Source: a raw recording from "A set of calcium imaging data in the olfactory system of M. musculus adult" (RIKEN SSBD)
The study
In vivo two-photon GCaMP imaging at several levels of the adult mouse olfactory system (sensory neuron cell bodies, their axon terminals in glomeruli, mitral/tufted cells), comparing activity during nasal airflow and during odors at several dilutions.

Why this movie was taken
It is one recording of a concentration series, here amyl acetate 1:100000 with periodic airflow, one artificial sniff per 0.6 s (odor, dilution and airflow inferred from file labels; the sniff period also from the series' signals). It shows mitral/tufted cells, probably dendrites in glomeruli (inferred); GCaMP variant not recorded. Both panels show the same 509 x 24 µm strip, 0.66 µm per pixel. Top: gray fluorescence, lightly smoothed. Bottom: dF/F against the mean of 41-46 s, blurred by 4 µm, offset not subtracted: black no change, red +30%, yellow +80%, white +150% or more, blue -25%, cyan -50%. 188 frames, 0.106 s apart, each the mean of 3 scans, cover 41.0-60.8 s of 315 s. Stimulus times are not recorded; the first of six presentations is inferred to start at about 48 s. No motion or bleaching correction; the narrow strip cuts off structures.

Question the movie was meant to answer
Does mitral/tufted fluorescence change with the airflow cycle or around the inferred odor onset, and if so where and when?

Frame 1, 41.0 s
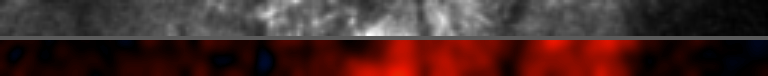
Mitral and tufted cells are the bulb's output neurons. Each principal cell typically sends one apical dendrite into a single glomerulus, where its tuft receives glutamate from sensory axons that share one odorant receptor. Periglomerular and short-axon cells shape that input, and granule cells inhibit the lateral dendrites. Calcium enters through voltage-gated channels and NMDA receptors during depolarization, so GCaMP reports dendritic excitation, smoothed by its slow kinetics. In other work, sensory neurons also respond to airflow pressure [PMC8007577], so clean air alone can drive glomeruli at the sniff rhythm. The experiment asks how dilute amyl acetate changes activity already paced by 0.6 s artificial sniffs.

About 7 s before the inferred odor onset, the output dendrites are already unevenly active. Two neighbouring territories, roughly 100 and 80 µm wide, sit about 20% above their own 41–46 s mean, with patches near +30%, while the neuropil on either side stays near baseline. Mouse glomeruli have a median effective diameter of about 78 µm [PMC12686850], so these widths and the narrow quiet gap suggest two glomeruli, each excited as a unit. The brightest resting neuropil only partly overlaps them, so the elevation is not simply dense labelling. An airflow-driven peak is the likely cause, but spontaneous bursting or slight tissue movement could look similar in one frame.

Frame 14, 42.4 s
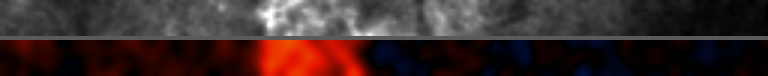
The output dendrites are following the airflow rhythm, but individual glomeruli do not join every cycle equally. Across the central neuropil fluorescence peaked at 41.0, 41.6 and 42.2 s and fell about 20% below its own mean at 41.4 and 42.0 s. That 0.6 s spacing matches the artificial sniff and weakens the earlier alternative of irregular spontaneous bursting. The troughs need not mean inhibition, since the reference mean includes the peaks.

A third territory, about 70 µm wide and only weakly active in the first two sniffs, rose to about +32% at 42.2 s and +44% at 42.3 s. It is still near +30% now, while the middle dendrites have returned to baseline; the right-hand territory barely responded to this sniff. Its sharp border and undisplaced dendritic texture argue against sideways movement, though axial movement could contribute to the shared dips.

Probably this glomerulus received stronger airflow-driven input on this sniff and fired a larger, later-decaying burst. In slices, tufted-cell excitation, glutamate spillover and gap junctions can synchronize all the principal cells of a glomerulus. Odor is not yet expected.

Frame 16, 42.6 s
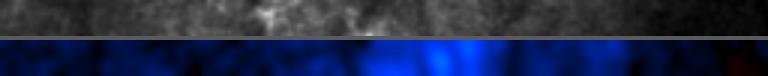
The late-firing glomerulus shuts down within the same sniff, and the whole field reaches its next trough together. Its dendrites drop from a peak of about +44% to slightly above their mean by 42.5 s and about 8% below it at 42.6 s, so the burst lasted roughly 0.3 s, within one cycle.

The middle dendrites, already at baseline, fall further, to roughly −20 to −25%, while the right-hand territory, which skipped this sniff, falls only to about −10%. This trough follows those at 41.4 and 42.0 s on the 0.6 s schedule, strengthening the link to airflow.

Probably sensory input wanes between sniffs, calcium entry stops, and pumps and exchangers clear the dendrites. Periglomerular and granule-cell inhibition may hasten this, but GCaMP cannot separate inhibition from lost excitation. The dendritic texture dims in place and keeps its relative contrast, which argues against sideways shift or gross defocus. Small axial movement could still contribute to so fast a shared fall.

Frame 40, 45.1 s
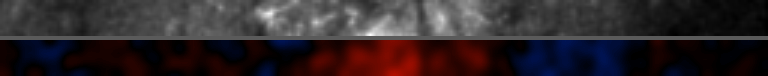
The output dendrites keep cycling around their mean without drifting up or down, and the glomeruli still differ in how they share each cycle. The middle dendrites peaked at 42.8, 43.4, 44.0 and 44.6 s, one peak per 0.6 s sniff, with troughs near 43.2, 43.8, 44.4 and 45.0 s. This regularity ties nearly every cycle there to airflow.

The late-firing territory joined the 43.4 s peak at about +17% but only reached its mean at 44.6 s, while the middle stood at about +22%. The right-hand territory joined at 43.4 and 44.6 s and barely rose at 42.8 and 44.0 s. Now the next sniff is lifting the middle dendrites to about +7 to +15%, yet the right-hand territory is still slightly below its mean.

A thin dark line crosses the roughly 100 µm middle territory. Excitation is now higher on its near side, whereas at 43.4 s the far side was stronger, but both sides rise and fall together in every sniff. One glomerulus with modest internal differences is the simpler reading, though two with shared timing remain possible. Probably input strength varies between glomeruli and sniffs; axial movement alone would not readily produce these opposing changes.

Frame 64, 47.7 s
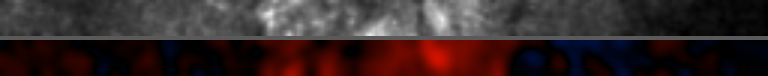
The output dendrites remain locked in airflow-paced cycling, but each glomerulus joins with its own strength. They fell together below their mean at 45.6, 46.2, 46.8 and 47.4 s. The late-firing territory fired strongly in the 45.8 s sniff, reaching about +31% at 45.9 s, one frame after the middle's peak, and was still raised at 46.0 s when the middle was back near its mean.

It then all but skipped the next two sniffs, reaching only its mean at 46.4 s and staying just below it at 47.0 s. The right-hand dendrites joined both at about +20% and stayed up roughly 0.1 s longer than the middle, which peaked at about +13 to +20% each time. Fixed wiring alone cannot give such changing participation. Probably afferent drive, or inhibition gating it, varies from sniff to sniff.

Now the middle is near +12 to +16%, just after its peak, highest just beyond the dark line, and the late-firing territory has partly rejoined at about +8%, while the right-hand one skips. The deepest dip, at 46.8 s, lies at the late-firing territory's bright outer edge, where axial movement could contribute. Nothing exceeds earlier airflow peaks, so no odor response is evident.

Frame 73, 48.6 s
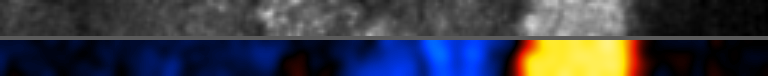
One glomerulus breaks away from the shared airflow rhythm with what is probably the first odor response. Its dendrites, the right-hand territory about 80 µm wide, jump from their mean at 48.5 s to about +97% now, at least twice any airflow peak so far and about four times their own. Its surround stays near baseline, and the neighbouring middle dendrites are about 20–25% below their mean.

All the glomeruli fell together at 48.0 s, then rose at 48.2 s, this one to about +25%, close to an ordinary airflow peak. The new surge comes in the trough phase, 0.6 s after the last dip, about 0.1 s before the neighbours would be due to rise. Probably amyl acetate recruited its receptor-matched sensory axons strongly and at an earlier sniff phase; in other work, odors shift mitral-cell timing this way. Since stimulus times are inferred, a spontaneous burst remains possible.

The neighbours' dip matches earlier troughs, so lateral inhibition is not shown. Dendrites brighten within fixed, sharp borders, which argues against movement.

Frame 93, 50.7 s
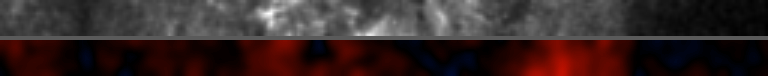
Amyl acetate probably now recruits a second glomerulus, and the sniffs pace both responses. The late-firing glomerulus, about 70 µm wide, climbs from near its mean at 48.6 s to about +83% at 48.8 s, falls to +8% at 49.2 s, returns to about +80% at 49.4 s, then manages only +6% at 50.0 s. The right-hand glomerulus reaches about +150%, the scale's limit, in the same two sniffs and +89% at 49.9 s, falling only to about +55–65% between. It starts about 0.1 s earlier, while the middle is in its trough, so an advanced phase and a sustained component may coexist. Receptor sensitivity or input latency probably differs.

The middle glomerulus keeps its rhythm but is suppressed. Its 48.8 and 49.4 s peaks reach only about +4% on the near side and −5% on the far side, against +10 to +27% before odor, and its far-side troughs deepen to about −32%. It had not missed a sniff before, so this suggests lateral inhibition through short-axon, periglomerular or granule cells, or reduced afferent drive; in other work, suppressed mitral/tufted calcium usually accompanies reduced glutamate input [PMC8059884].

By 50.0 s the middle is back to about +10 to +20%, and the right-hand response decays to +8% by 50.4 s, probably as odor input ended or adapted. Ordinary airflow peaks follow at 50.6 s.

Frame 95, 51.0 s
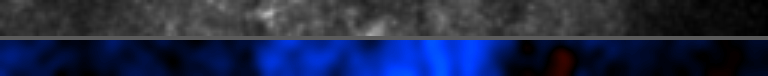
The output dendrites have returned to the airflow rhythm, and the central glomeruli now drop together into the next trough. From a peak at 50.5–50.6 s, the middle dendrites are back near their mean at 50.7 s, 10–14% below it at 50.8 s and about 20–25% below now; the late-firing glomerulus follows to about −16%. This dip comes 0.6 s after the one at 50.3–50.4 s and is about as deep as the pre-odor troughs, so lingering odor-evoked inhibition is not needed to explain it. Probably sensory drive wanes between sniffs and calcium is cleared, possibly helped by local inhibition.

The right-hand glomerulus, the strongest odor responder, falls less. Its excitation shrinks from about +14% across most of its width to a narrow core just above its mean. Residual calcium or weak continuing input to some dendrites could hold it up.

The sharp dip beyond the dark line occurs in dendrites that dim without shifting sideways, though axial movement could still deepen it.

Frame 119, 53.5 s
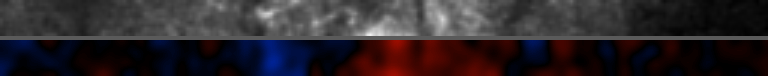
The output dendrites stay in airflow-paced cycling after the odor response, and the late-firing glomerulus joins some sniffs and not others. It rose to about +16% at 51.3 s, one frame after the near side of the middle territory peaked at about +22%. In the next sniff the middle reached about +15 to +22% at 51.8 s, but this glomerulus got no higher than its mean. It rejoined at about +10% at 52.4 s and +26% at 53.1 s, strongest at its outer edge, again about one frame behind the middle.

When it fires it therefore tends to trail slightly, while its strength varies widely; input latency could set the lag, and near-threshold drive or local inhibition the variation. Now the next sniff is lifting the middle to about +10% while it is still just below its mean.

The 53.1 s peak stays below its strongest airflow peak before odor, and the strongest odor responder reaches only about +10–15% per sniff, so renewed odor drive is unlikely. Such unequal changes argue against axial movement as the sole cause.

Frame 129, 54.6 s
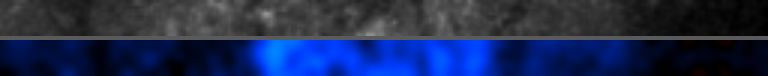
The output dendrites stay airflow-paced, but the late-firing glomerulus joins only weakly for two sniffs. After its 53.1 s burst it climbs back only to its mean at 53.6 and 54.1 s, then falls to about −23% and −26%, while the middle dendrites peak at about +15 to +21% each time. Probably its airflow drive is near threshold; synaptic depression or local inhibition after a burst could also weaken the next responses.

The strong odor responder rises with the middle to about +21% at 53.6 s but decays more slowly: it is still at +18% at 53.7 s and +7% at 53.8 s, when the middle is already 8% below its mean.

Now the central glomeruli share a deep trough, about −20 to −26% and lowest in the late-firing glomerulus, about 0.6 s after the last. The middle's normal peak just before argues against bleaching there. Dendrites dim in place, so probably drive waned between sniffs and calcium cleared, although axial movement could deepen the dip.

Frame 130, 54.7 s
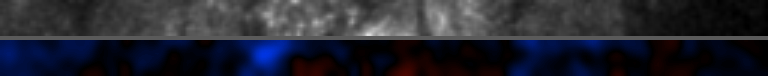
The central glomeruli leave the shared trough within about 0.1 s, probably as the next sniff's sensory input depolarizes their dendrites. Middle dendrites on both sides of the dark line climb from about −20 to −25% to their mean, a relative rise of roughly 30% in one frame. Calcium entry can be this fast, since voltage-gated channels open within milliseconds, and fast GCaMP variants could follow it.

Recovery is uneven. The late-firing glomerulus rises almost as much, from about −26 to −4%, so it is joining this sniff. Its outer edge, a patch about 20 µm wide, lags at about −14%, locally near −20%, perhaps a dendritic subset with weaker or later input. The right-hand odor responder, which had fallen less, stays slightly below its mean.

The dendritic puncta look distinct again, but they brighten about in proportion to the surrounding neuropil, without a clear gain in relative contrast. Return to focus therefore need not explain this rebound, although small axial movement cannot be excluded.

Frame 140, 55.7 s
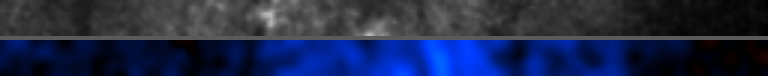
The output dendrites pass through two more airflow-paced cycles, and within each one the glomeruli peak and recover on different schedules. Middle dendrites peak at 54.8 and 55.4 s, with shared troughs at 55.2 s and now, keeping roughly the 0.6 s sniff period.

In the first cycle the strong odor responder reaches about +18% at 54.9 s and is still near +9% at 55.0 s, when the middle is slightly below its mean. This supports its slower decay, but its second rise is only about +8%. Probably its afferent input varies in strength between sniffs.

The late-firing glomerulus joins both sniffs, at about +19% and then +25%. In the second, its outer edge, which lagged at 54.7 s, carries the brightest patch at about +40%. The glomerulus is still near +18% at 55.5 s while the middle is back near its mean. Longer-lasting input or slower calcium clearance could explain this.

Such staggered decay is hard to explain by axial movement alone, and the puncta keep their relative contrast in the troughs. No renewed odor response is evident.

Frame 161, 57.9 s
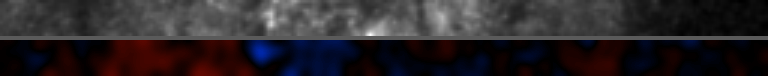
The output dendrites keep cycling with airflow, but the balance among glomeruli changes from one sniff to another. After the 55.7 s trough, the odor responder reaches about +18% at 56.0 s, level with the near side of the dark line, while dendrites beyond it reach only about +8 to +14%. Those far dendrites dominate two sniffs later, going from about −23% at 56.9 s to +27% at 57.2 s. Central dendrites then share another trough at 57.5 s and peak again at about +15 to +20% by 57.8 s, keeping the 0.6 s rhythm. Probably afferent drive or local inhibition varies between sniffs.

Now the middle is back at its mean, and the flanking neuropil left of the centre is still raised by about 6%, down from 9%. It probably decays more slowly, or receives later input, than the centre.

Puncta fade in the 55.7 and 57.5 s troughs roughly in proportion to the neuropil around them, so these dips need no loss of focus. The bright outer edge of the late-firing glomerulus, locally about 15% down now, has changed shape slightly, making small tissue movement possible there. No renewed odor response is evident.

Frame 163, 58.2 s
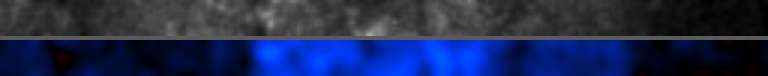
The central glomeruli fall together into the next airflow trough, probably because sensory input wanes between sniffs and calcium is cleared faster than it enters. Their dendrites go from near their mean to about −13 to −16% by 58.0 s and −21 to −24% now, with the lowest patches beyond the dark line and at the left edge of the centre. The dip comes about 0.6 s after the one at 57.5 s and is no deeper than earlier ones, so extra inhibition need not be invoked. The strong odor responder falls only to about −12%.

The flanking neuropil left of the centre is still slightly above its mean at 58.0 s and drops below it only now. This favors later or slower decay there over a peak still to come, perhaps from later input.

The dip stops sharply at the centre's left border, as glomerular units would predict. Puncta look slightly softer, so small axial movement may add to it.

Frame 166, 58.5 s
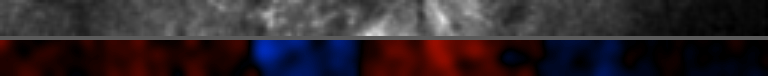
The next sniff excites only part of the output network. Dendrites on both sides of the dark line rebound from about −21 to −24% to roughly +20% at 58.4 s, two sniffs after their 57.2 s peak, and are already falling. The near side passes its mean by 58.3 s while the far side is still slightly below; the far side is now marginally higher. This offset is small beside their shared rise and fall, so it suggests slight latency or clearance differences rather than separate units.

The late-firing glomerulus recovers only partly, to about 8% below its mean, and the odor responder barely reaches its own, showing no lagged peak. Probably weak afferent drive or local inhibition makes them largely miss this sniff. Neighbours in the same plane rise fully across a sharp border, so return to focus alone cannot explain which glomeruli rise.

The left flanking neuropil rises to about +7% with the middle and is still at +4%, favoring slower decay over much later input.

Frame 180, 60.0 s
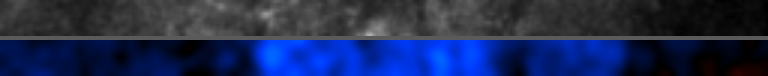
The late-firing glomerulus rejoins the airflow rhythm for one strong sniff, together with its middle neighbours. From a shared trough at 58.7–58.8 s, about −17 to −21%, its dendrites surge to about +28% at 59.0 s while the middle reaches roughly +19 to +25%; all are slightly below their mean by 59.2 s. This co-activation, just after a sniff it largely missed, fits near-threshold drive. The strong odor responder reaches only about +10%, a little later, at 59.1 s, so renewed odor input is not evident.

The next sniff is a normal one: after a trough at 59.3 s the middle returns to about +19 to +24% at 59.5 s, with the late-firing glomerulus weaker at about +13% and the odor responder near +11%. The left flanking neuropil peaks one frame later, near +9%, and is still raised at 59.7 s.

Now the central dendrites share a trough of about −20 to −25%, on the 0.6 s schedule, and even the flank dims slightly. Drive has probably waned, though puncta look a little softer and axial movement may add to the dip.

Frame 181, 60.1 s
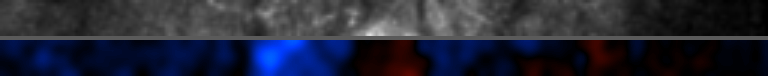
The middle glomerular dendrites leave the trough within about 0.1 s, probably as the next sniff depolarizes them and calcium enters. The near side of the dark line goes from roughly −20% to slightly above its mean, while the far side climbs from about −25% to just below. Both rise by a similar amount, as at 58.3 s, so any difference in latency or input strength between them is small. The strong odor responder recovers almost simultaneously, to about its mean, so its lag is not fixed.

The late-firing glomerulus has risen only from about −23 to −15%, lowest at its outer edge. Return to focus alone cannot explain such a sharp difference between neighbours in one plane. Probably its drive is still weak, late or inhibited, and one frame cannot separate these.

The bright patch at the near side brightens with its surroundings and keeps its pattern, so movement is not evident in this lead. Nothing exceeds ordinary airflow levels.

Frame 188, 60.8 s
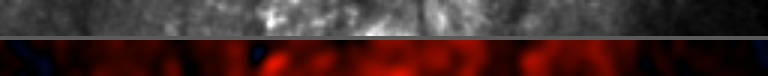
The output dendrites complete one more airflow cycle and enter the next, with the late-firing glomerulus trailing its middle neighbours by about 0.1 s. The middle dendrites peak at roughly +20 to +23% at 60.2 s, when that glomerulus is only slightly above its mean. It reaches about +16% at 60.3 s as they subside to about +11%. After a shared trough at 60.6 s, 0.6 s after the last, the order repeats: the middle is raised by 60.7 s and the late-firing dendrites only now, at about +11%. Its low signal at 60.1 s was therefore lateness rather than a missed sniff. Probably its afferent input arrives later or local inhibition delays it.

The strong odor responder rises to about +7% in the first sniff and +12% in the second, ordinary airflow levels. Puncta are sharp at 60.2 s, before the late-firing rise, favoring calcium entry over refocusing. A dim spot beside its brightest edge suggests slight local tissue movement there too.

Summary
Mitral and tufted cells relay glomerular input out of the bulb. Their dendrites, probably grouped into three active glomeruli here, take up calcium when each artificial sniff drives sensory axons, then clear it. From 41.0 s the central dendrites rose and fell every 0.6 s, mostly between about +20% and −20 to −25% of their mean; the middle glomerulus joined every sniff outside the odor response, its two neighbours only some. At 48.6 s the right-hand glomerulus broke away, reaching about +97%, then about +150% at 48.8 and 49.4 s and +89% at 49.9 s. The late-firing glomerulus reached about +80% in two sniffs, at 48.8 and 49.4 s, falling to +8% between. Meanwhile the middle glomerulus lost most of its airflow peaks. The right-hand response had decayed to +8% by 50.4 s, and ordinary cycling continued to 60.8 s with no further odor-sized event. Probably amyl acetate briefly recruited two receptor-matched inputs on top of airflow-driven excitation and suppressed a third; waning drive, adaptation or local inhibition could have ended the response.

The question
Partly. Fluorescence clearly changes with the airflow cycle: the middle dendrites peak once per 0.60 s from 41.0 to 60.8 s, and the flank left of the centre follows weakly, about ±5%, and roughly 0.05 s later. Dendrites shift sideways by less than about 0.3 µm between peaks and troughs, and puncta nearly keep their relative contrast, so movement probably adds little, though small axial movement is not excluded. Near the inferred onset, two glomeruli respond within fixed borders, the right-hand one from 48.6 to about 50.2 s over three sniffs and the late-firing one from 48.7 to about 49.6 s over two. The right-hand one starts about 0.1 s before the neighbours' usual rise. Attributing this to odor remains probable: onset is inferred, only one presentation is shown, and there is no odor-free control.

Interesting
The middle glomerulus is suppressed during the odor response. Its near and far sides peak at only about +4% and −5% at 48.8 and 49.4 s, against about +18% on other sniffs, and its far-side troughs at 49.2 and 49.8 s are the deepest of the movie. It misses no other sniff, so I am fairly sure of the suppression here but not of its cause. Lateral inhibition is possible; in other work, suppressed mitral/tufted calcium usually accompanies reduced glutamate input [PMC8059884]. Averaging all six presentations, imaging glutamate, then silencing short-axon or granule cells would test it.

The late-firing glomerulus trails the middle by about 0.03 s on average, sometimes by 0.1 s (60.2–60.8 s), and its strength varies widely, from +44% at 42.3 s to no rise above its mean at 46.4, 51.8, 53.6, 54.1 and 58.4 s. Near-threshold drive or variable inhibition could explain this. I am confident of the variability, less of its cause. Varying airflow strength while imaging its sensory axons would test it.

Dendrites on the two sides of the thin dark line rise and fall almost as one, with small differences (45.1, 57.2 s) and stronger odor-time suppression on the far side. One glomerulus crossed by a vessel or septum is likely, two with similar input possible. Confidence is moderate. Volumetric imaging with a structural marker, or filling single cells, would tell.

